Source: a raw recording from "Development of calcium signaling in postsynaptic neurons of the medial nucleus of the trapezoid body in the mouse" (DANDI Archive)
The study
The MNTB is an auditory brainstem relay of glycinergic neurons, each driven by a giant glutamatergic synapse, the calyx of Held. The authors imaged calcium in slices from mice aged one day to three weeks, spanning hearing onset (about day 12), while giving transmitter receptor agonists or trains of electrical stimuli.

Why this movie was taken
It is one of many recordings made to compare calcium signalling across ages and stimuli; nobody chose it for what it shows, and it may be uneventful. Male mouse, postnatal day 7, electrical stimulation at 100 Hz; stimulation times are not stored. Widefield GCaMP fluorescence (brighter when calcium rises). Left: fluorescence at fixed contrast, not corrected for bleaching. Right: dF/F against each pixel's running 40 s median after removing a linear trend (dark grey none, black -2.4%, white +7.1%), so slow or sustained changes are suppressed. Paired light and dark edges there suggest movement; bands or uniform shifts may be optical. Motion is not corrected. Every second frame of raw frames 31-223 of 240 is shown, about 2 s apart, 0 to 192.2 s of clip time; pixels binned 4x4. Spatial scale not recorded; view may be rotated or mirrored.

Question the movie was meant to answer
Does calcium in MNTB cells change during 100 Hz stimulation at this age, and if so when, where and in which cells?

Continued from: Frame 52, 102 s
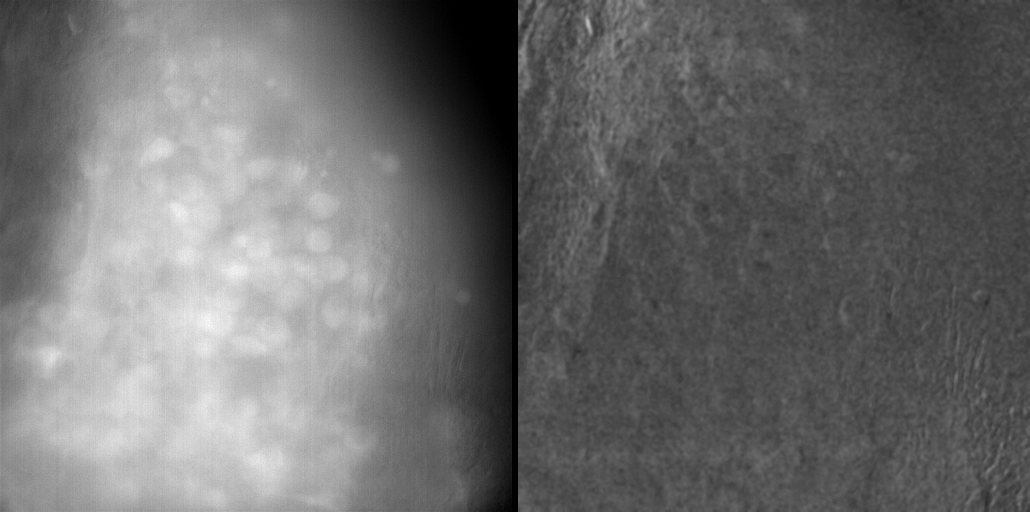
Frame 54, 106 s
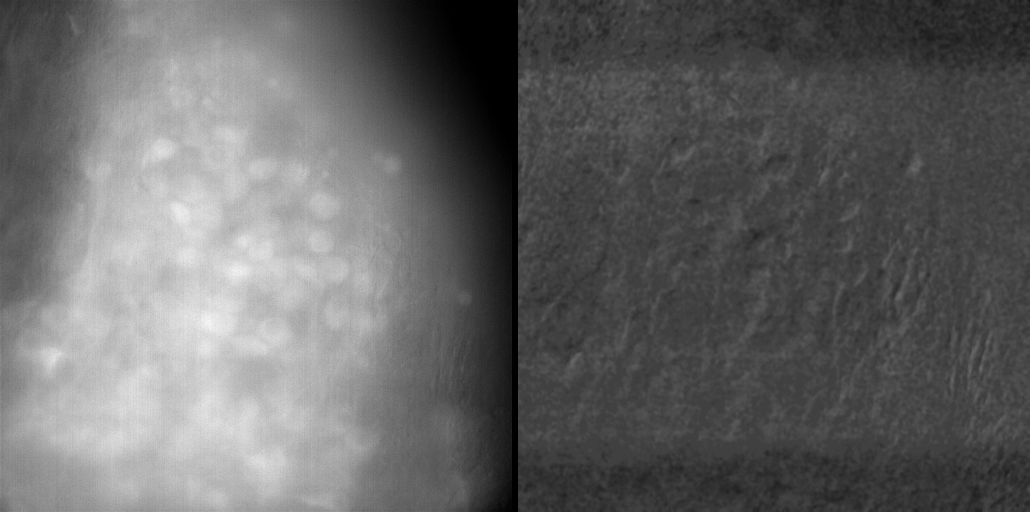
The principal neurons still show no convincing calcium response; instead the slice shifts again. Between 104 and 106 s the somata move slightly together in one direction. Thin light crescents, some with dark counterparts, appear along many of their borders and along fibres on one flank of the nucleus. An isolated marginal soma carries the clearest light patch, but it sits toward the side the tissue moved to rather than filling the cell. Calcium entering beneath a calyx should have spread through such compact somata by now, so displacement explains the pattern better, although a weak response in single cells could be hidden under these edges.

The central neurons were even and featureless at 104 s, just before this shift. The outer nucleus dimmed optically in that frame along with fibres and cell-poor tissue, and most of it recovers by 106 s without any filled, cell-shaped afterglow. The streaks along the opposite fibre tract fade as the new edges appear, which again points to tissue changing position rather than calyx axons starting and stopping firing.

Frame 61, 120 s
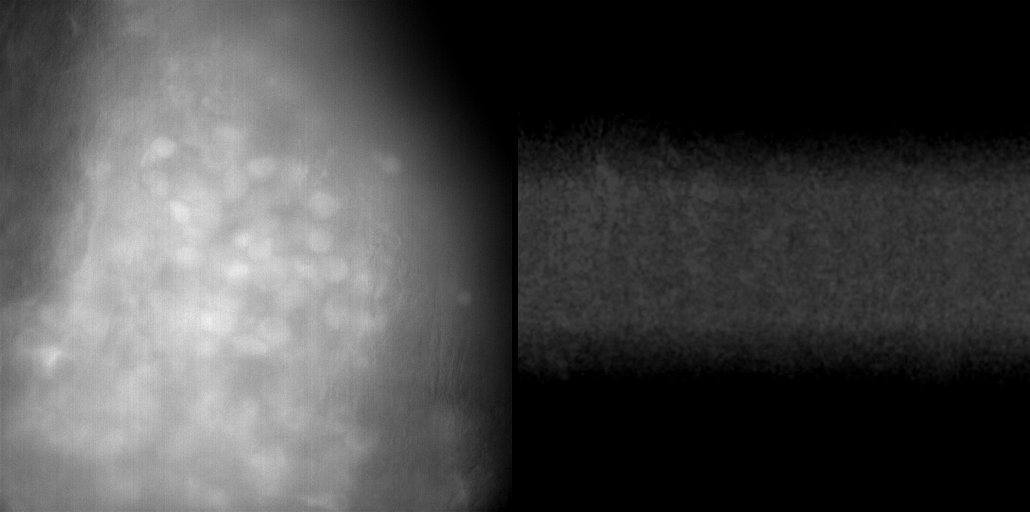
The principal neurons show no soma response while the slice settles again. From 108 to 112 s the crescents on somata and the streaks along the fibres fade together, and the isolated marginal soma loses its light patch without ever filling. That shared fading supports displacement over a weak response in that cell. By 116 s no soma stands out in dF/F. The very smooth centre at 116 s is weak evidence, since pixels lying at their own running median show nothing.

The general brightening that arrived with the slice shift is now subsiding: raw fluorescence over the nucleus falls by about 1.2% between 106 and 120 s, roughly twice as fast as it was fading over the 30 s before the shift. Fibres fade similarly and cell-poor tissue nearly as much. That could be bleaching plus continued relaxation of the tissue, or slow clearance of diffuse calcium in neuropil and deep cells; the shared time course cannot separate them.

At 120 s the outer nucleus falls below the scale along with fibres and cell-poor tissue. This is optical rather than calcium clearance. It hides the outer somata, while those in the central strip mostly match the tissue between them.

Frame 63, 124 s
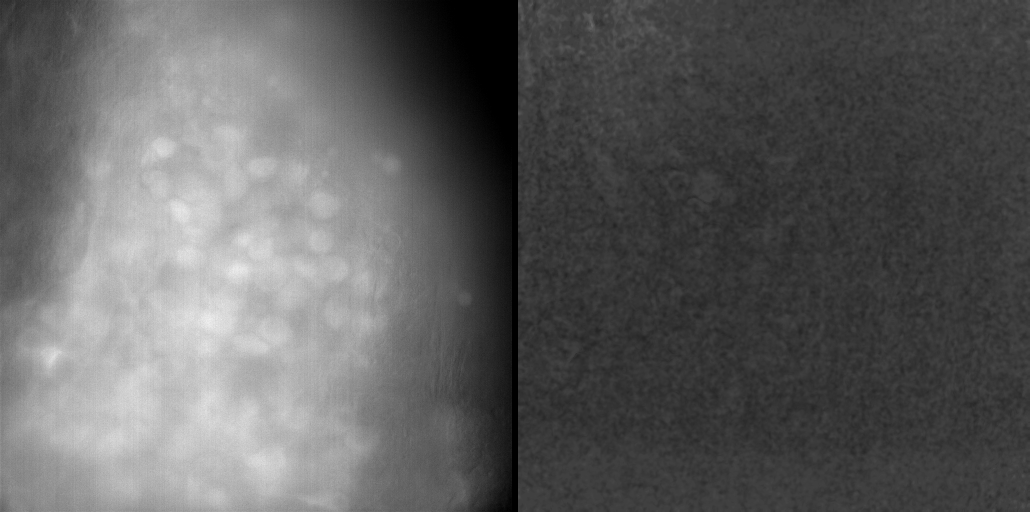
The principal neurons as a population stay at resting calcium, including one spot that invites a second look. Near the edge of the central strip, beside a sharp soma, a cell-sized patch looks faintly light in dF/F from 120 to 124 s. A small cytoplasmic calcium rise could look like this, but the raw fluorescence of the patch does not rise above the level it has held against its surroundings since the slice shift. The light patch therefore reflects the running baseline rather than calcium entry, and the weak ring on a neighbouring cell may have the same origin. The gradual appearance also argues against a 100 Hz train, which should produce a larger, more abrupt rise.

The outer nucleus stays optically dark through 122 s, then recovers everywhere by 124 s. No strong cell-shaped afterglow appears there, though a modest response could have decayed during the longer gap of at least two frames. Light streaks returning along the nearby fibre tract suggest that the slice is still drifting slightly.

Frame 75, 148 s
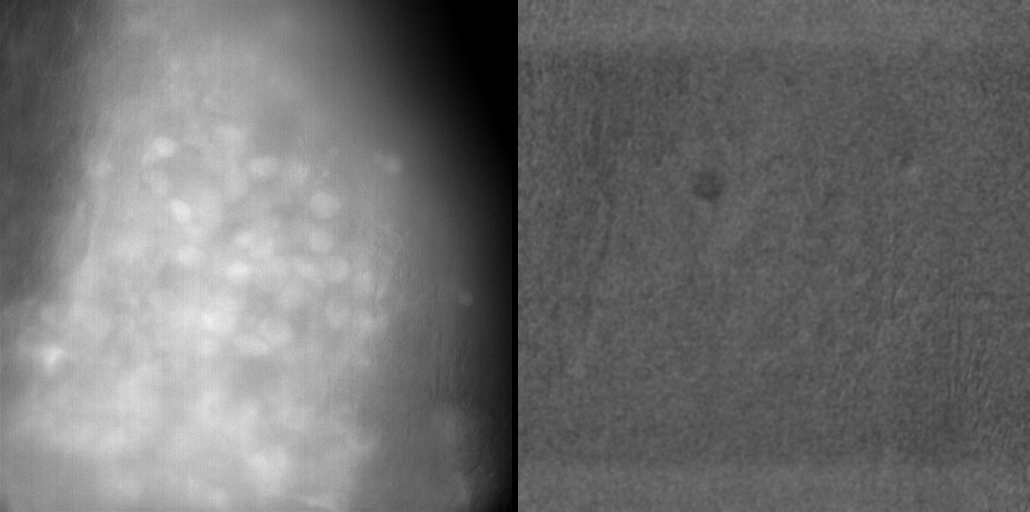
One small, cell-sized patch near the edge of the central strip loses fluorescence while the neurons around it stay steady. From about 130 s its raw signal falls slowly against its surroundings, by about 1.3% at 148 s, with no rise beforehand. In dF/F it fades from faintly light to dark by 140 s. Its edge lies beside a sharp, bright soma and over a blurred, rounded cell, so it cannot be assigned to a single neuron. Falling resting calcium in a deep cell, swelling or indicator loss in a damaged one, a local focus change, or something drifting across the light path could all produce it. A slow, solitary loss over nearly 20 s is not what a 100 Hz train should evoke, and without a preceding rise it is not recovery from a response.

The other somata show no filled response. The gentle brightening from 136 s covers cells, fibres and cell-poor tissue alike, by about 0.5% in the raw signal, so it is not calcium entry into particular cells. Fibre and soma edges at 128 and 144 s fade again, indicating further small slice shifts.

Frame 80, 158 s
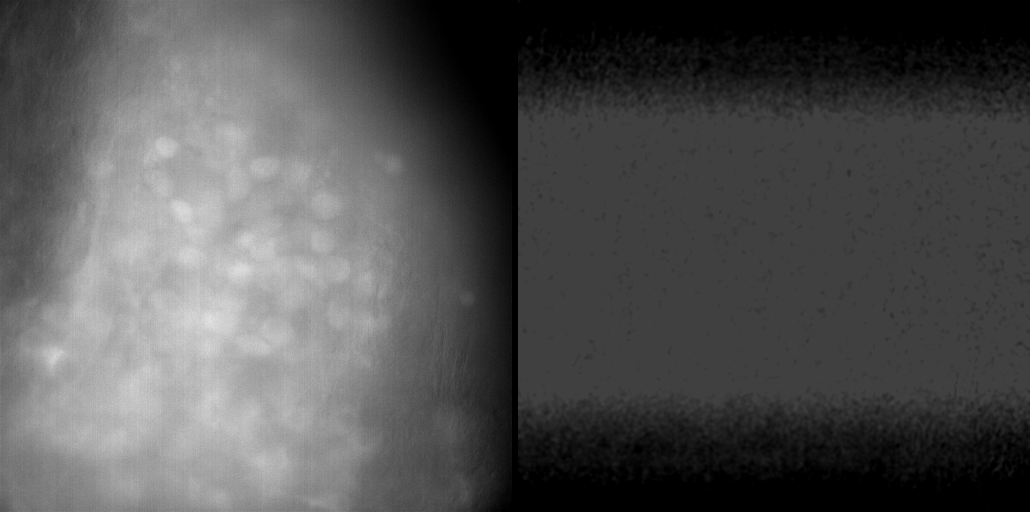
The whole tissue dims here, and no principal neuron shows an identifiable calcium response. Raw fluorescence over the nucleus falls by about 2.6% between 148 and 158 s, much faster than the earlier fading, with somata, fibres and cell-poor tissue falling together while the slice slides by a pixel or so. A loss shared this widely is more likely optical or focal than calcium clearance confined to principal neurons, though return of a diffuse calcium elevation cannot be excluded. The running median hides most of it in dF/F. The faint mottling at 154 s and the featureless centre at 156–158 s are what remain when pixels lie at their own median, so neither is evidence of quiet or of activity.

The dark, cell-sized patch fades from dF/F by 156 s, but its raw signal does not recover: it slips a little further, to about 1.6% below its surroundings. The loss is therefore lasting, and calcium has not risen again there. The outer dimming at 158 s is optical and hides the cells at the margins.

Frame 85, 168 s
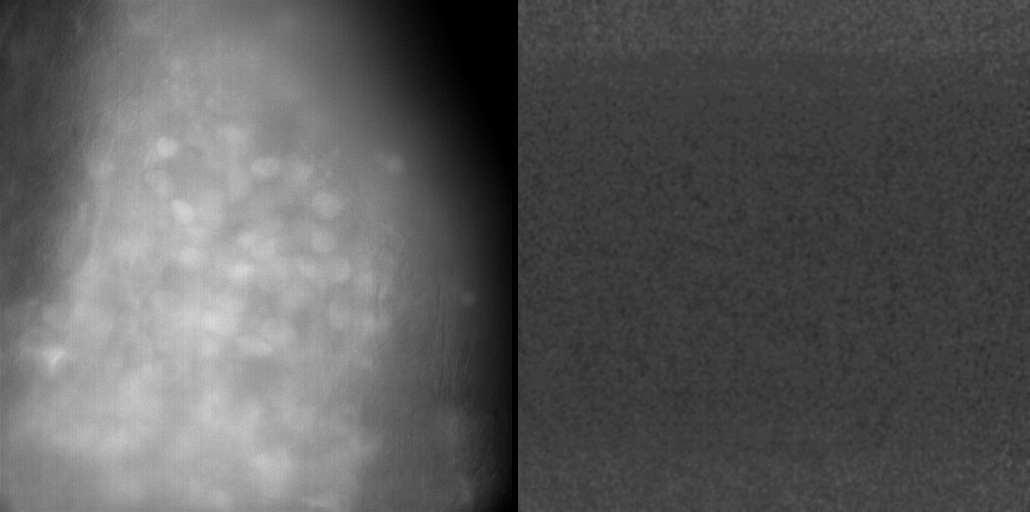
The principal neurons show no response as the general dimming ends. Raw fluorescence over the nucleus drops nearly another 1% between 158 and 162 s, in cells, fibres and cell-poor tissue alike, then levels off to a slow decline. A strong 100 Hz drive through the calyces should instead have lifted whole cell bodies above the tissue for a second or more. From 162 to 168 s the central strip no longer sits exactly at its running median, so its pixels vary visibly, and the variation is a fine, random grain that follows neither somata nor fibres. A small rise, or one cleared between frames, could still be lost in it, and a slow rise would be suppressed.

The outer somata hidden at 158 s are readable again by 160 s, with no cell-shaped afterglow. The small swings that follow are shared by cells, fibres and cell-poor tissue, so they are optical. Soma and fibre borders show almost no paired edges from 162 s, which indicates that the slice is nearly still. The cell-sized patch stays about 1.7% dimmer than its surroundings in the raw signal, invisible in dF/F only because the loss has become its baseline.

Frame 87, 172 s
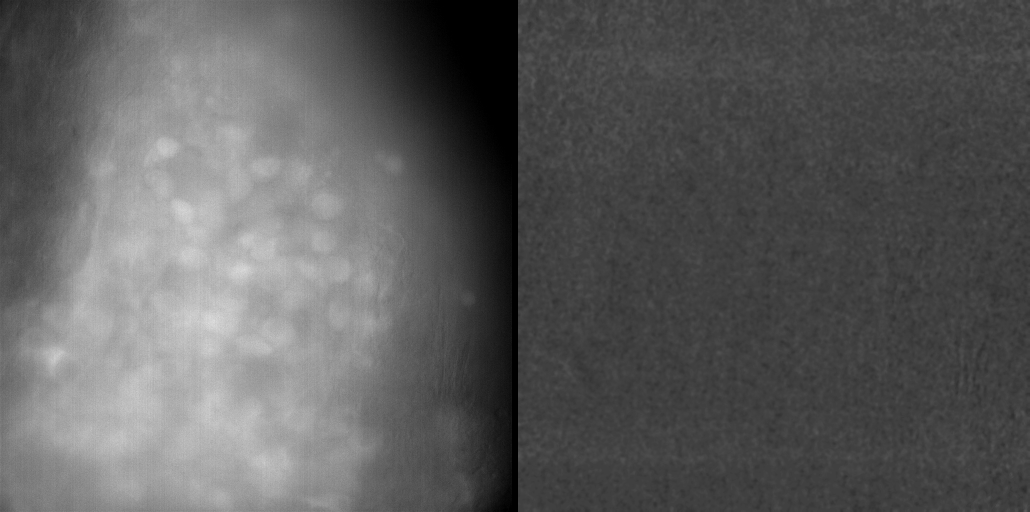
The principal neurons stay at resting calcium. At 170 s the outer nucleus falls below the scale for one frame, together with fibres and cell-poor tissue, so this is the optical flicker again rather than calcium clearance. Those cells are unreadable at that moment. The central strip, which holds many of the sharpest somata, can be read at 168, 170 and 172 s, and none of its cells rises above the fine grain.

By 172 s the outer somata are readable again and none keeps a cell-shaped glow, so a large calcium load during the dim frame is unlikely; a small or quickly cleared one is not excluded.

Faint, closely spaced light and dark streaks return along the fibres on the flank opposite the bright marginal process, with a weaker trace near that process. The slice has probably begun to shift slightly again, since a calyx-axon volley should brighten fibres without paired dark lines.

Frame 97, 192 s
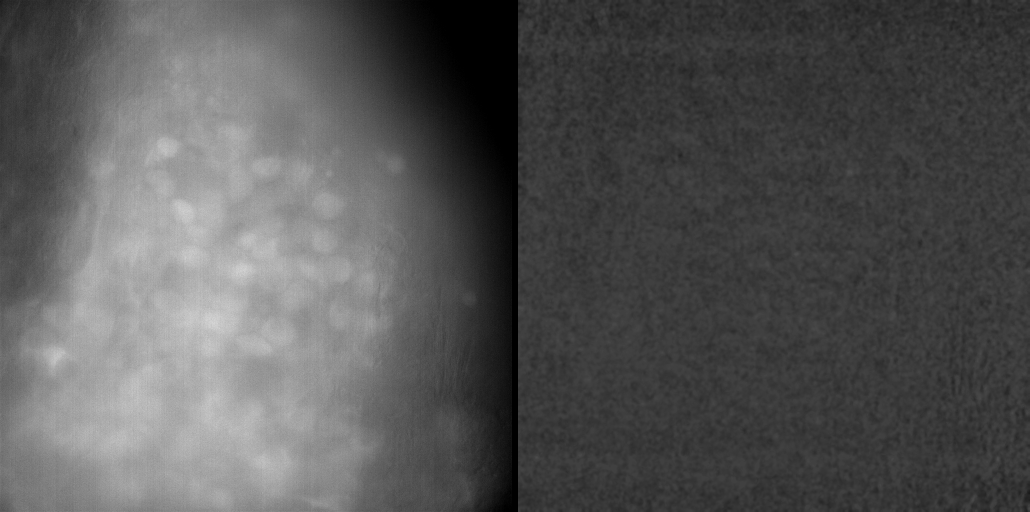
The principal neurons end the clip with no identifiable calcium response. From 176 to 188 s nearly all the nucleus can be read, apart from outer margins that dim optically at 182 and 188 s, and no soma rises above the fine grain. At 186–188 s a thin, faint light arc appears near one soma border, but it never fills the cell and is gone by 192 s. It accompanies returning streaks along the fibre flank, so slight slice movement explains it better than entry beneath a calyx. The weak dimming at 192 s spans cells and fibres alike, so it is not calcium clearance.

Over the whole clip, no cell showed the abrupt, filled rise expected from a strong 100 Hz drive. Other P7 recordings of this stimulation respond from 92 s, so the train here probably coincided with the slice shift at 92–94 s. That does not show that these neurons cannot respond: calyx axons may have been cut or unrecruited, and the shift and general brightening could hide a small or diffuse rise.

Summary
MNTB principal neurons are compact cells, each normally driven by one calyx of Held. From other work, a high-frequency train releases glutamate, which depolarises the soma; calcium enters through NMDA receptors and voltage-gated channels, and pumps, exchangers and buffers clear it. At P7 this machinery is still maturing.

Here no soma showed an abrupt, filled GCaMP rise, alone or with its neighbours, from 0 to 192 s. The main event came at 92–96 s: the slice moved by about a sixth of a soma diameter and changed focus, and raw fluorescence stepped up 2–3% in nucleus and fibres and 1–2% in cell-poor tissue. Two other P7 recordings of 100 Hz stimulation also brighten from 92 s, so the train probably fell here. The raw signal then sank slowly, and fell again by about 3.5% in the nucleus between 148 and 162 s, in fibres and cell-poor tissue too. These steps lie on top of bleaching and were mostly hidden by the running median.

Smaller slice shifts came at 10–14, 34, 68–72 and 104–106 s. One cell-sized spot lost about 1.7% against its surroundings from 130 to 162 s and did not recover. Brief flashes and dimmings (such as 16, 42, 52, 80 and 158 s) spanned cells, fibres and cell-poor tissue, so they were optical.

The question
This movie answers only partly. It shows no identifiable stimulus-evoked calcium change in any single cell. Around the probable train, after realigning the cells, no soma had a transient above its surroundings larger than about 0.15% of the signal; the same test finds responding somata in another P7 recording. A diffuse rise in neuropil and deep cells could be part of the broad brightening at 92–96 s, but movement and focus change could produce it too. Quiet is best documented at 50, 54–60 and 78 s, and from 162 to 188 s apart from 170 s; these are probably not stimulated periods.

It cannot show that P7 neurons fail to respond to 100 Hz. The stimulus time is inferred, not recorded, the axons may not have been recruited, and 2 s sampling, haze and the slice shift could hide small, brief or shared rises.

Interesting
1. The slice shift and the broad brightening coincide with the time when other P7 slices respond. The coincidence is clear; whether any of the brightening is calcium is not. It could be neuropil and deep somata, or tissue moved or refocused as the train was delivered. Repeating the train with glutamate receptors blocked, and with a calcium-insensitive reference label, would separate them.

2. A cell-sized spot beside a sharp soma dimmed slowly from 130 s and stayed dim. No rise preceded it, so it is not recovery from a response. It could be a deep cell losing indicator or lowering its calcium, a local focus change, or drifting debris. Confidence in a calcium origin is low. Two-photon imaging with a reference label would tell.

3. Somata differ greatly in resting GCaMP brightness, and several have dimmer centres. The differences are clear; their cause is not. They could reflect expression, depth, resting calcium or health. Dim centres suggest indicator excluded from nuclei. In neonatal neocortical slices, neurons with filled nuclei are associated with injury and do not take part in evoked activity (PMC11232372). Ratiometric or lifetime imaging with a viability dye would test this here.

